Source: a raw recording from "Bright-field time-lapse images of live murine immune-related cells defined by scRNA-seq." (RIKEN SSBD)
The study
The depositors filmed single live mouse cells in bright field, then isolated each with an automated cell picker and profiled it by single-cell RNA sequencing, which gave its type. One set covers three cell lines (T cell, leukemia, hematopoietic progenitor); the other covers primary blood CD4+ T, CD8+ T and B cells.

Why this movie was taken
It is one of many recordings in a collection pairing live images with sequencing-based cell types, and was not chosen for a particular event. This cell was typed as the leukemia line; that the lines were imaged as a mixture is inferred from the file name. Greyscale transmitted light, Nikon Ti2-E inverted microscope, 20x objective, one focal plane; brightness is optical contrast and depends on focus, not a reporter. 30 frames, 1 min apart, 0 to 29 min. The field is a 32 x 32 µm crop, enlarged 4x to 400 x 400 px (0.08 µm per pixel; original 0.32 µm), with fixed contrast. The crop appears re-centred on the cell (inferred), so travel across the dish cannot be read. No treatment is recorded; medium, temperature and substrate are unknown.

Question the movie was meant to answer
What do the shape, outline and internal texture of this cell look like over 29 min, and how, if at all, do they change?

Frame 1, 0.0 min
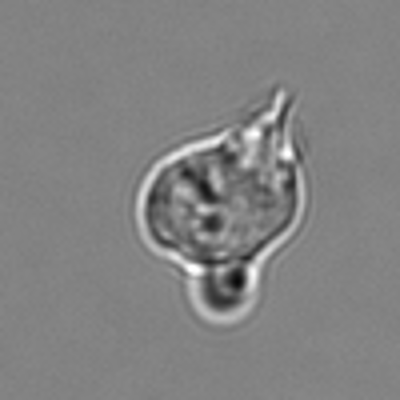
The subject is a single mouse leukemia-line cell, a blood-lineage cell about 13 µm across, filmed live before its RNA was sequenced. Its shape is set by the actin cortex, a thin contractile meshwork under the plasma membrane. Where myosin squeezes the cortex and the membrane detaches or the cortex weakens, cytoplasm pushes out a rounded bleb. Where actin polymerises against the membrane, the cell makes thin ruffles or spikes, and adhesion can hold drawn-out membrane as retraction fibres. With no treatment recorded, the movie tests how these processes reshape the cell on their own over half an hour.

The cell is already polarised rather than round. One side tapers into pointed, fold-like projections about 5 µm long, probably ruffles or a tethered tail. The opposite side carries a smooth knob about 5 µm wide, joined through a neck and holding a dense inclusion. The knob could be a bleb, a uropod-like rear, or an attached small cell or fragment; one frame cannot separate these, nor say which end leads. The main body has a continuous, smooth margin, which suggests an intact membrane, and a grainy interior with a few dense patches, probably organelles or nuclear features. No nuclear boundary can be identified with confidence.

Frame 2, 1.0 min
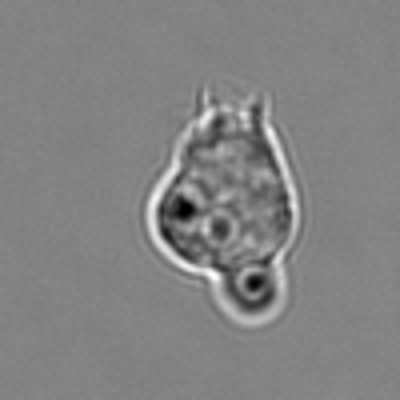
The cell is travelling toward its projection end while rebuilding it, which points to active actin turnover there. Judged against the faint fixed texture of the background, it moved about 4 µm in this minute and the knob came along behind, so the projection end is the front. The single slanted, tapering cluster has become a broad end bearing two short spikes about 4 to 5 µm apart, with fine folds and a faint veil of membrane between them. This fits a ruffling, actin-driven edge better than one fixed tether, although the spikes could still be adhesive.

The body has narrowed from about 13 to 12 µm and extended toward this end, and one flank now has a shallow indentation. Local cortical contraction probably redistributes cytoplasm, but rotation could contribute to the shape change.

The knob persists at the opposite pole, so the cell keeps its two-ended polarity. Its dense inclusion now sits farther from the neck, ringed by a halo. Trailing makes a uropod-like rear more plausible, but a slow bleb or a dragged fragment is not excluded. Two bodies now stand out inside, a very dense one near the flank and a ringed one deeper, about 5 µm from the inclusion, through organelle movement or a focus change.

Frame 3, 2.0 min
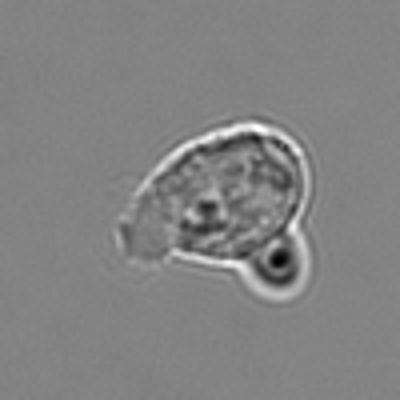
The cell has reoriented its active end and now spreads it as a thin sheet. Where two spikes framed a faint veil, a smooth, low-contrast apron about 4 µm wide reaches beyond the grainy cytoplasm, with a short fold at its tip. Organelles are missing from it, as expected where a dense actin network excludes them, so it is probably a lamellipodium; this strengthens the ruffling reading over a passive tether.

The sheet now lies roughly 105° around the body from the knob instead of nearly opposite. The knob swung only about 25° while the front swung about 125° in the same sense, so turning of the cell can explain a small part at most; the cell mainly dropped the old front and built a new one on the flank. It moved about 3 µm meanwhile, and the rear gained more ground than the front did. Two-ended polarity is therefore looser than it seemed, with a front that can jump while the knob stays behind.

The knob keeps its size and inclusion, unlike a quickly retracting bleb. The very dense body near the flank is no longer distinct; a patch lies deeper, but cannot be matched to it.

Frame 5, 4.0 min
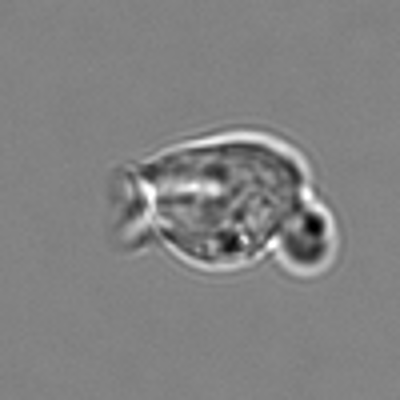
The cell is going through a cycle of spreading and ruffling as it advances. By 3 min the small apron had widened into a ragged front about 9 µm across, and the leading edge had moved about 7 µm over the dish while the rear gained less than half of that. The sheet lacks the bright rim of the thicker body, and fine grain runs into it, so it is probably a flat, actin-driven lamella that cytoplasm is entering. A minute later that sheet is gone. Blurred folds stand beyond a sharp boundary, but their outer limit lies about where the sheet ended and the rear has moved up 2 µm. The edge therefore stalled, and probably folded or lifted out of focus, rather than being swept far back. A bright streak running about 5 µm into the body is probably a membrane crease, though its depth is unknown.

The knob's neck broadened at 3 min, one flank running smoothly into it, then pinched in on both sides. This favours a uropod-like part of the cell over an attached fragment, though rotation could mimic it. Front and knob are now about 150 to 160° apart, so the axis bends but persists.

A dense body about 2 µm wide stays near one flank, possibly a vesicle or droplet.

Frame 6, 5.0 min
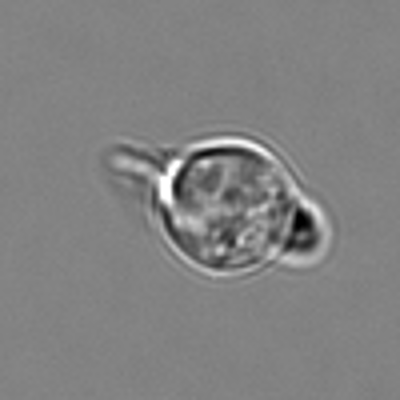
The cell has rounded up while moving forward, chiefly because its rear caught up. It travelled about 6.6 µm across the dish in this minute and the knob advanced about 7 µm, so the taper was filled from behind rather than pulled back. The body shortened from about 13 to 11 µm along the axis while its width hardly changed, so it now looks nearly circular. Actomyosin contraction at the rear and in the cortex probably drew it together and made it taller, although tilting could also shorten its outline. The long streak inside has gone, which fits a membrane crease that smoothed out as the cell rounded.

The fan of folds has been replaced by one blurred, finger-like projection about 5 µm long, standing ahead of where the folds were. It is probably a ruffle or lifted protrusion, and its blur suggests that it lies outside the focal plane.

The knob has flattened against the body. Its neck is no longer pinched and one flank runs smoothly into it, yet a thin boundary still separates the two. That line could be cortex beneath a bleb, a fold, or the contact with an attached fragment, so the earlier preference for a uropod was too strong.

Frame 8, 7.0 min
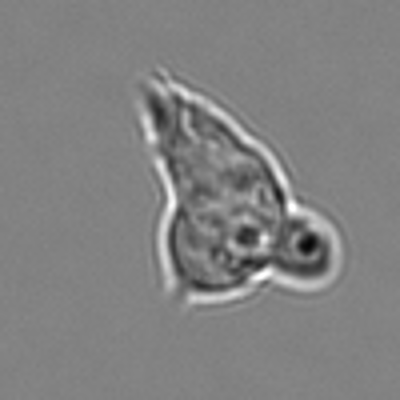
The cell has ended its rounded phase and spread again, stretching into a wedge. At 6 min, after another 4 µm of travel, the finger had given way to a blurred stub, and a thin, angular membrane sheet stood beside it, so actin was probably rebuilding the front. Over the next minute the body lengthened from about 11 to 18 µm. The tip gained about 3 µm over the dish while the knob hardly moved, so the cell stretched from a nearly stationary rear. Grainy cytoplasm now extends well into the taper, meaning the body itself has deformed, probably by actin-driven protrusion combined with cortical squeezing. The ragged tip and straight or inward-curved flanks suggest tension between front and rear attachments, though adhesion is not directly visible. A small point at the opposite corner may be a second anchor.

The knob is rounder and pinched at its neck again, with its dense inclusion ringed by a halo. The boundary line has faded, weakening but not excluding an attached fragment. The dense body inside the cell, if it is the same one, moved about 2 µm closer to that inclusion between 6 and 7 min.

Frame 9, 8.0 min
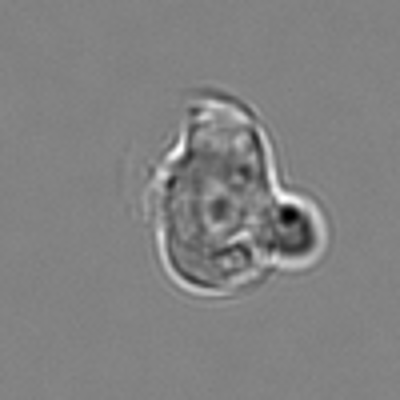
The cell has brought its rear forward and replaced its tapered wedge with a blunt front, shortening from about 18 to 16 µm. Across the dish the rear jumped about 7 µm while the foremost edge gained only about 2 µm, so this is the catch-up stroke that follows the stretch at 7 min, probably driven by actomyosin contraction toward the rear. The ragged tip is gone. A rounded cap about 5 µm wide now bulges from that end, slightly ahead of where the tip lay, and faint, blurred folds fringe the neighbouring flank below a step in the outline. The cap's edge has reversed contrast, so it may be thin or raised out of focus, and a lamella cannot be told from a low bleb. The small point at the opposite corner has vanished into a smooth margin; if it was an anchor, it was released as the rear moved.

The knob persists, but its inclusion has moved from near the centre to the margin, so the contents are mobile or the knob has turned. A new short crease has appeared in the body near its neck, perhaps from local buckling. The body's dense patch, if the same one, is fainter and slightly farther from the inclusion, so its earlier approach was not sustained.

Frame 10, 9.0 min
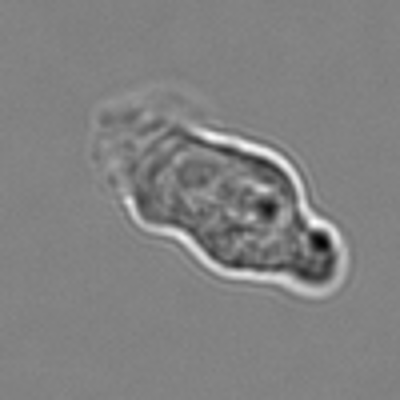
The cell has straightened into a front-to-rear axis, with a broad, thin sheet at one end and the knob at the other. The rounded cap is gone. In its place, a ragged fan about 10 µm across reaches 5 to 6 µm beyond the grainy body, making the whole cell nearly 25 µm long. The leading edge gained about 11 µm over the dish in this minute while the rear gained only about 3 µm, so this is true protrusion, probably an actin-driven lamella. It may have grown from the flank folds seen at 8 min, which already lay nearly opposite the knob. Curved bands at its base suggest folds or membrane swept rearward.

The knob has narrowed to about 4 µm, and one flank now runs into it almost without a neck, while a notch remains on the other. With no clear dividing line, and with the knob at the trailing end, this again favours a uropod-like rear, although an overlapping fragment could look similar. The inclusion stays at the knob's margin. The internal crease has smoothed out, and a dense body is sharper but still about 5 µm from the inclusion, so its contrast may reflect focus.

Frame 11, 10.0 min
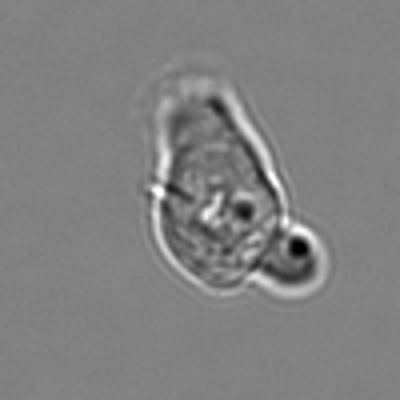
The cell has moved its body into the ground its fan had covered and steered into a narrower front, so its axis bends again. It travelled about 10 µm in this minute, its longest step so far, and the rear advanced about 11 µm. The fan, about 10 µm across, is replaced by a blunt, grain-poor taper about 5 µm wide, with only a faint, blurred veil at the tip, reaching about 7 µm farther along the axis. Thus the sheet was overrun and replaced rather than withdrawn: the front went on growing toward one side while actomyosin probably drew the rear after it. Front and knob now lie about 140° apart rather than nearly opposite. The two dense bodies, one in the knob and one in the main body, keep almost the same spacing and direction, so the front steered while the cell as a whole hardly turned.

Where the former fan's edge met the flank, a bright point now joins a dark line running about 2 µm inward. It may be a crease or remnant of gathered membrane.

The rear has rounded and the knob, again about 5 µm wide, is notched on both sides. The body's margin can be traced across its base, so the uropod reading at 9 min is weakened; a persistent bleb or attached fragment remains possible.

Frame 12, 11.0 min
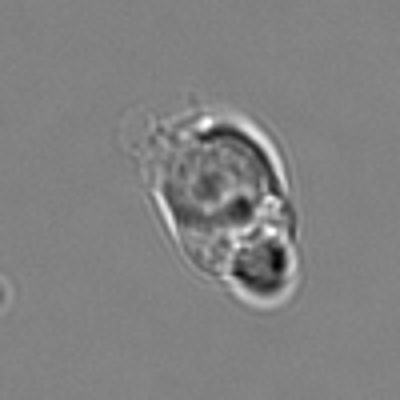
The cell has run on past its blunt taper and started ruffling on the adjacent flank. It travelled about 8.5 µm, with the rear gaining about 8 µm and the foremost edge about 5 µm, so the body shortened from about 17 to 13 µm (without the knob) by catch-up from behind. The end that carried the taper is now a smooth, rounded margin, while actin assembly probably restarted beside it, producing ragged fine folds and a faint membrane loop. Front and knob shifted in opposite directions around the body, so a simple in-plane turn cannot explain the new axis. The bright flank point and its dark line are gone, which fits a short-lived crease.

The knob, still about 5 µm wide, now sits closer in or partly overlaps the body. A bright, granular border separates them, which weakens a simple uropod reading and makes an attached fragment more plausible, though a folded-back bleb could look similar. Its inclusion is elongated along the margin. A dark band runs from the body's dense patch toward the opposite flank, bounding a rounded region with a second dark spot near its middle; this may be the nucleus with a nucleolus, or a thicker region, and a focus change is also possible.

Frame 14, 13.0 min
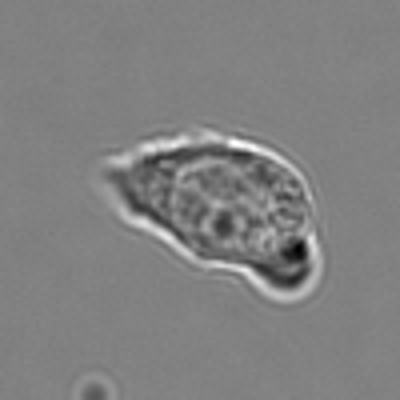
The cell keeps advancing, about 4 and then 7 µm in successive minutes, and gathers its ruffled end into a tapered front while its rear knob merges more smoothly with the body. By 12 min the body had become a smooth oval with a tuft of short spikes opposite the knob. A minute later the spikes were gone and grainy cytoplasm filled a wedge ending in a blurred point, about 19 µm from the knob's far side. Front and rear moved forward by similar amounts, so actin-driven protrusion and contraction at the rear were probably well matched here.

The bright border at the knob's base has gone and cytoplasm appears continuous into it, so the attached-fragment reading at 11 min is weakened and a uropod-like rear is again favoured, though overlap could mimic this. The inclusion remains, now compact near the knob's base.

A thin curved line now partly encloses a region about 7 to 8 µm wide, probably the nucleus. The haloed dense body inside it could therefore be a nucleolus rather than a vesicle. Granules crowd between this region and the rear, as organelles often do in migrating leukocytes (lysosomes and endocytic vesicles gather in the uropod [PMC8184920, PMC9763939]).

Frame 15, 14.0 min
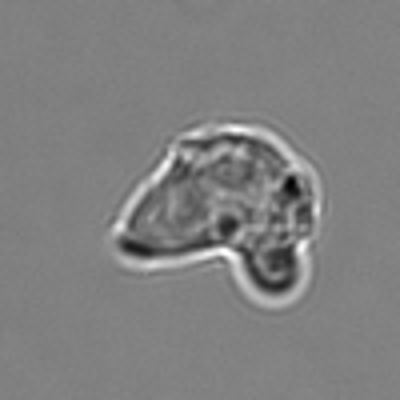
The cell has bent its axis sharply, swinging its front toward the knob's side, so the two now lie roughly 110° apart rather than about 155°. It still moved almost 7 µm over the dish, with the rear advancing more than the front. The blurred point has become a wedge with a nearly straight edge about 9 µm long between two corners. Actin-driven spreading on one side, with cortical tension pulling the edge taut, could produce this, though tilting may contribute. The wedge's smoother interior, crossed by faint streaks, fits a thinner, organelle-poor front.

The knob is rounder again, with a deep notch on its front-facing side, but no clear line cuts it off from the granular cytoplasm. Its dense inclusion has faded to a paler patch, while a very dense body now sits about 6 µm away near the rear margin of the main body. If the inclusion moved there, the two share cytoplasm; a different granule coming into focus is equally possible.

The haloed body now lies close to the notch, and the curved line around it is lost. The nucleolus reading at 13 min is therefore weaker, and a vesicle or droplet remains possible.

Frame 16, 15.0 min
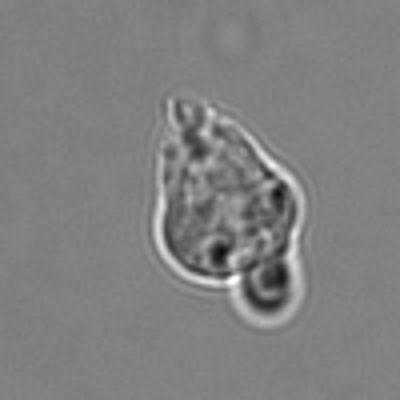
The cell has straightened its axis again, leaving the sideways wedge and pushing out a new front almost opposite the knob. The foremost edge gained about 7 µm over the dish and the rear about 4 µm. The wedge's far corner drew in by about 3 µm and is now a smooth, rounded margin, while a ragged, forked tip with two points about 3 µm apart stands well ahead of the old outline. Actin assembly probably took over on that side as actomyosin drew in the rest. The knob and the dense body near the rear margin kept nearly the same spacing and direction while the front shifted by roughly 95°, so whole-cell turning cannot account for it. Grainy cytoplasm extends well into the taper, so the body is deforming along with its edge.

The knob's inclusion is dark again while the rear dense body remains, so these are probably separate structures, and the 14 min idea that the inclusion had moved into the body now looks unlikely. The knob is rounder, and a dark line partly crosses its base, so cytoplasmic continuity is again uncertain. The haloed body stays near the rear margin.

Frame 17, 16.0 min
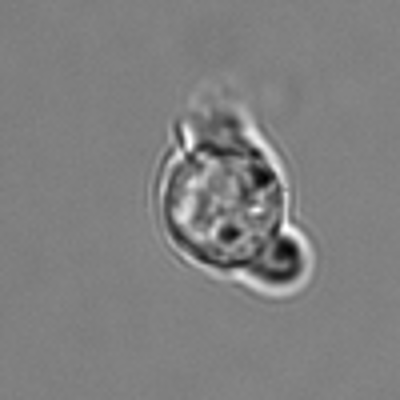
The cell has driven its grainy body forward into the ground held by the forked taper and rounded up, leaving a thin ruffle ahead. It travelled about 8 µm; the rear gained about 7 µm and the foremost edge about 5 µm. The granular body shortened from about 15 µm to a nearly circular 10 µm, so the rounding came mainly from the rear catching up, probably by actomyosin contraction behind a front that kept its ground. A sharp dark boundary now cuts the body off from an organelle-poor veil of folds reaching about 5 µm beyond it, blurred enough to be lifted out of focus. A straight spike about 3 µm long at the veil's base may be folded membrane or a retraction fibre. This repeats the rounding at 4 to 5 min, so the cell seems to alternate between stretching and catching up.

The knob's base has broadened, with one flank running smoothly into it and a notch on the other. A faint dark margin still crosses part of the base, so continuity stays unproven. The rear dense body stays about 6 µm and the haloed body just under 5 µm from its inclusion. A flank patch has darkened, through organelle crowding or a focus change.

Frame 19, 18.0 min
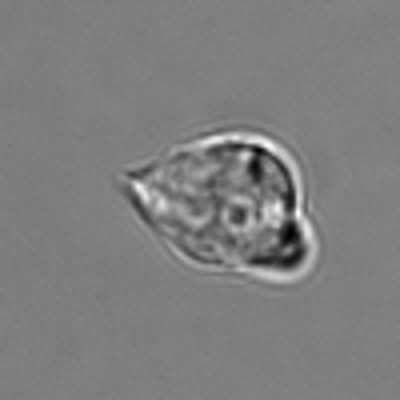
The cell has completed another round-up, stopped, and re-extended in a new direction. By 17 min it had moved on another 5 to 6 µm and its body filled the ground where the veil of folds had been, leaving a nearly circular outline about 11 µm wide with one short spike. A bright crescent along the adjacent flank is probably a fold or thickened edge left as membrane was gathered in. In the next minute its centre moved less than 1 µm, the first clear stall since 7 min, while the body stretched into a teardrop about 15 µm long, with grainy cytoplasm filling the taper almost to its tip. Cortical squeezing and actin growth probably redistributed the body sideways without net advance. The front swung about 75° in two steps while the knob shifted far less, so the cell repolarised rather than turned. The tip lies 4 to 5 µm from the former spike, so a link between them is only a guess.

The knob was pinched at 17 min but has now flattened into the body, with a broad base and no clear dividing line. This again favours a uropod-like rear, although overlap remains possible. The haloed body lies deeper in the cytoplasm, still 4 to 6 µm from the knob's inclusion, and looks vesicle-like.

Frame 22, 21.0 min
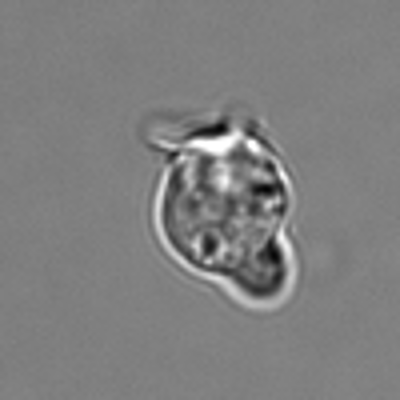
The cell is now moving slowly, about 2 to 3 µm per minute against an average of 5 to 6 µm up to 17 min, while it splits its front and abandons one branch. By 19 min the pointed tip had given way to an edge about 14 µm long, with a smooth lobe at one corner and ragged folds at the other. The interior between them was paler and more even, as if the body had flattened. Two actin-driven fronts probably competed, which could cost the cell speed: at 20 min the ragged corner was a smooth, rounded lobe beside the knob, while a small tuft remained at the other end. By 21 min that lobe had been drawn in and the body was nearly round, about 10 µm wide. The surviving end carried a blurred, lifted veil about 3 µm farther forward, with a bright fold at its base, so this branch had ruffled but not retreated.

The deep bright cleft beside the knob at 20 min vanished as the neighbouring lobe withdrew, so such borders can be transient folds; this modestly favours a uropod-like rear. The haloed body stayed 4 to 5 µm from the knob's inclusion, suggesting rear contents rearrange less than the front.

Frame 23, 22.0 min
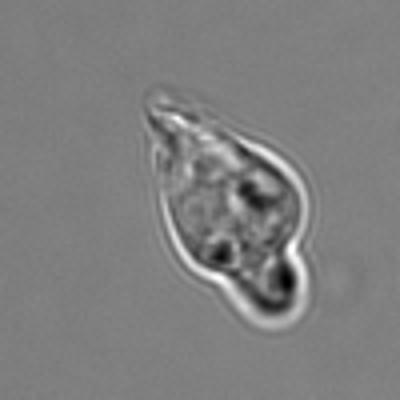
The cell has ended its third clear round-up and stretched out again, turning one end of the veil into a tapered front. The main body lengthened from about 10 to 16 µm in a minute, and the tip now lies nearly opposite the knob, near the veil's outer end. The tip gained about 4 µm over the dish while the rear gained less than 1 µm, so the cell stretched away from a nearly fixed rear and its centre moved only about 1.6 µm. The rest of the veil has been drawn into a smooth, taut flank, and its bright basal fold is reduced to narrow creases running into the taper. Actin growth probably persisted at that corner while cortical tension squeezed grainy cytoplasm into it, so a ruffle left by one round-up may seed the next extension.

The knob keeps a notch on one side and a smooth flank on the other, with no complete line across its base, again fitting a uropod-like rear without excluding overlap. Its inclusion and the haloed body remain about 5 µm apart. A dark, two-lobed patch now lies deeper from the flank; it may be the earlier flank patch, shifted as the flank bulged, or other contents coming into focus.

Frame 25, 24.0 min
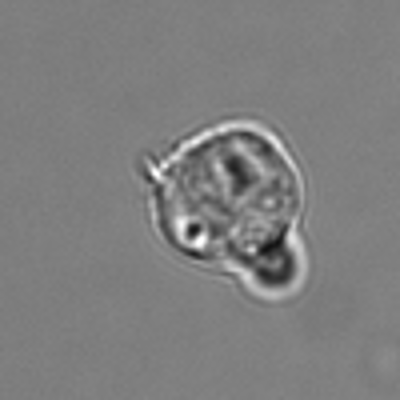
The cell has pushed its front a little further and then hauled its rear up to it, giving its fourth clear round-up. At 23 min the whole cell had reached almost 23 µm, and grainy cytoplasm filled a broader taper. One flank had turned concave with a dark crease, as if the cortex were pulled between front and rear. Within the next minute the rear jumped more than 7 µm over the dish while the foremost edge stayed within 1 µm of its place, leaving a nearly round body about 12 µm wide. So the front held its ground and the rear let go, probably drawn in by actomyosin; in neutrophils, uropod retraction depends on RhoA-activated myosin [PMC3808352]. A bright spike about 2 µm long remains about 3 µm from where the taper ended, roughly 140° from the knob; it may be what is left of the old tip.

The knob persists, but its compact inclusion is replaced by a dark band across much of its base, next to clustered granules. The inclusion may have shifted or defocused, or a fold may have formed, so continuity with the body is uncertain again. The haloed body has sharpened near the flank, probably because rounding changed its depth.

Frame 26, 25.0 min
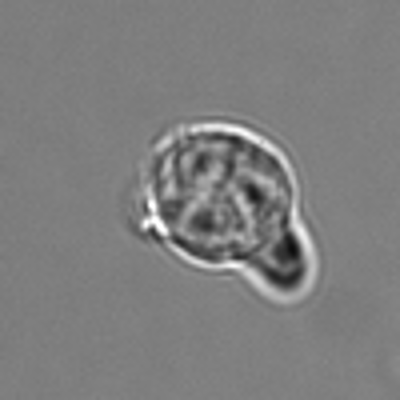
The cell stays rounded for a second minute, while membrane activity restarts along its front side. It advances by less than 2 µm. The body is still nearly circular, about 12 µm wide, so cortical tension probably outweighs any push from actin. The single spike has been replaced by a bright, forked tuft, and a blurred veil now fringes the neighbouring margin, where the smooth rim is broken and short creases run beneath it. This fits new ruffling, or folding of membrane left slack as the cell rounded. The tuft lies about 110° from the knob, whereas the spike lay about 140° away. The knob shifted slightly in the same sense, so some turning may contribute, but not enough to explain the whole change.

The knob has lengthened by about 1 µm and its flanks run more smoothly into the body. The dark band across its base is now a compact inclusion at one side, so the band was not a lasting partition. A faint curved margin still crosses the base, leaving continuity open. The haloed body has lost its sharp halo; a diffuse patch nearby may be the same structure out of focus.

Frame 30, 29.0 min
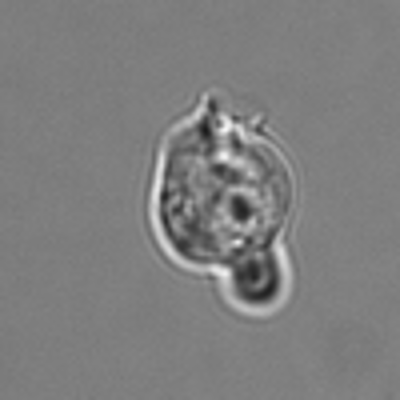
The cell stretches twice more while barely advancing, about 1.3 to 1.5 µm per minute, and ends the movie rounded with ruffling at its front. By 26 min the round body had extended to about 15 µm, ending in a thin, two-pronged front away from the previous tuft. A minute later the body was shorter and angular, with one spike about 3 µm long. It then stretched into a teardrop, nearly 22 µm including the knob. At 29 min the taper was lost into folds on a body about 11 to 12 µm wide, and the front edge fell back about 3 µm over the dish while the rear hardly moved. This round-up is therefore a real retraction of the front, unlike that at 24 min, when the rear caught up. Actin-driven protrusion probably no longer gained a hold that could pull the rear along, although adhesion and traction remain unseen.

Front and knob stayed within roughly 20 to 35° of opposite from 26 min, so the polarity axis kept its sense. Both shifted in the same sense at the end, so turning may contribute there.

At 28 min grainy material reached the knob's base with no clear partition, favouring a uropod-like rear; overlap is not excluded. Two haloed bodies are visible at 26 min, and one beside the knob's neck is sharp at 27 and 28 min on the other side from that seen at 24 min. It may be a second structure, or the same one carried across, so its identity is uncertain.

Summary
This leukemia-line cell migrates, with a changing front ahead and a persistent knob behind. The crop is re-centred, but the faint fixed background texture, and debris that stays put relative to it, show that the cell covered about 116 µm in 29 min and ended about 106 µm from its start, a nearly straight path away from the knob. It averaged about 5.5 µm per minute to 17 min, then about 2 µm per minute. For comparison, activated human T cells on ICAM-1 averaged about 5 µm per minute [PMC3428288].

The front spread as sheets (3, 9 min), tapers (7, 13, 15, 18, 22–23, 28 min) and ruffles. Often the front extended over a slow rear (6–7, 8–9, 21–22 min), then the rear jumped forward (7–8, 9–10, 23–24 min). Most round-ups up to 24 min were therefore catch-up from behind rather than retreat of the front; at 28–29 min the front did fall back, by about 3 µm. Actin assembly at the front and actomyosin contraction toward the rear probably drive this, but neither was labelled.

The front moved around the body more than the knob did, as at 1–2 and 14–15 min, so the cell steered by repolarising rather than by turning as a whole. No division or lysis was seen.

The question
The movie answers the question clearly for shape and outline, and only partly for internal texture. The cell alternates between a nearly round body 10–12 µm wide (5, 16–17, 21, 24–25, 29 min) and tapered or spread forms up to about 25 µm long (9 min), often switching within a minute. Its outline is smooth on the flanks, ragged at the changing front, and knobbed at 0 through 29 min.

The interior stays grainy, with haloed dense bodies and a dark inclusion in the knob that fades or shifts at times. A possible nuclear outline appears at 11 and 13 min. Focus and cell tilt limit tracking of these structures. One untreated cell cannot show whether this behaviour is typical of the line; a second leukemia-line cell measured the same way ended only about 12 µm from its start, and a progenitor-line cell stayed rounded and ended less than 1 µm away.

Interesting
1. The knob lasts all 29 min and trails throughout, whereas blebs typically expand in 10–30 s and retract over 1–2 min [PMC4632591]. A uropod is the best reading (moderate confidence), and another cell of this line made a similar necked, granule-bearing knob continuous with its body. A dragged fragment would also trail, and a border crosses the base at 11 min, so this stays possible. Membrane dye with confocal sections, photobleaching of a cytoplasmic dye, and CD44, a uropod marker in T cells [PMC2808253], would test it.

2. The cell slows about threefold after 17 min although it goes on stretching and rounding. At 19 min its front is split, and at 28–29 min an extension is lost without the rear following. Poorer grip or competing fronts could explain this (low confidence). Traction or adhesion imaging with an F-actin reporter at a few seconds per frame would separate them.

3. A haloed body usually lies 4–7 µm from the knob's inclusion (about 8 µm at 3 and 12 min, if correctly matched). Two such bodies at 26 min mean it may not be one structure. A vesicle, droplet or nucleolus could explain it (low confidence); DNA, lipid and lysosome dyes would identify it.

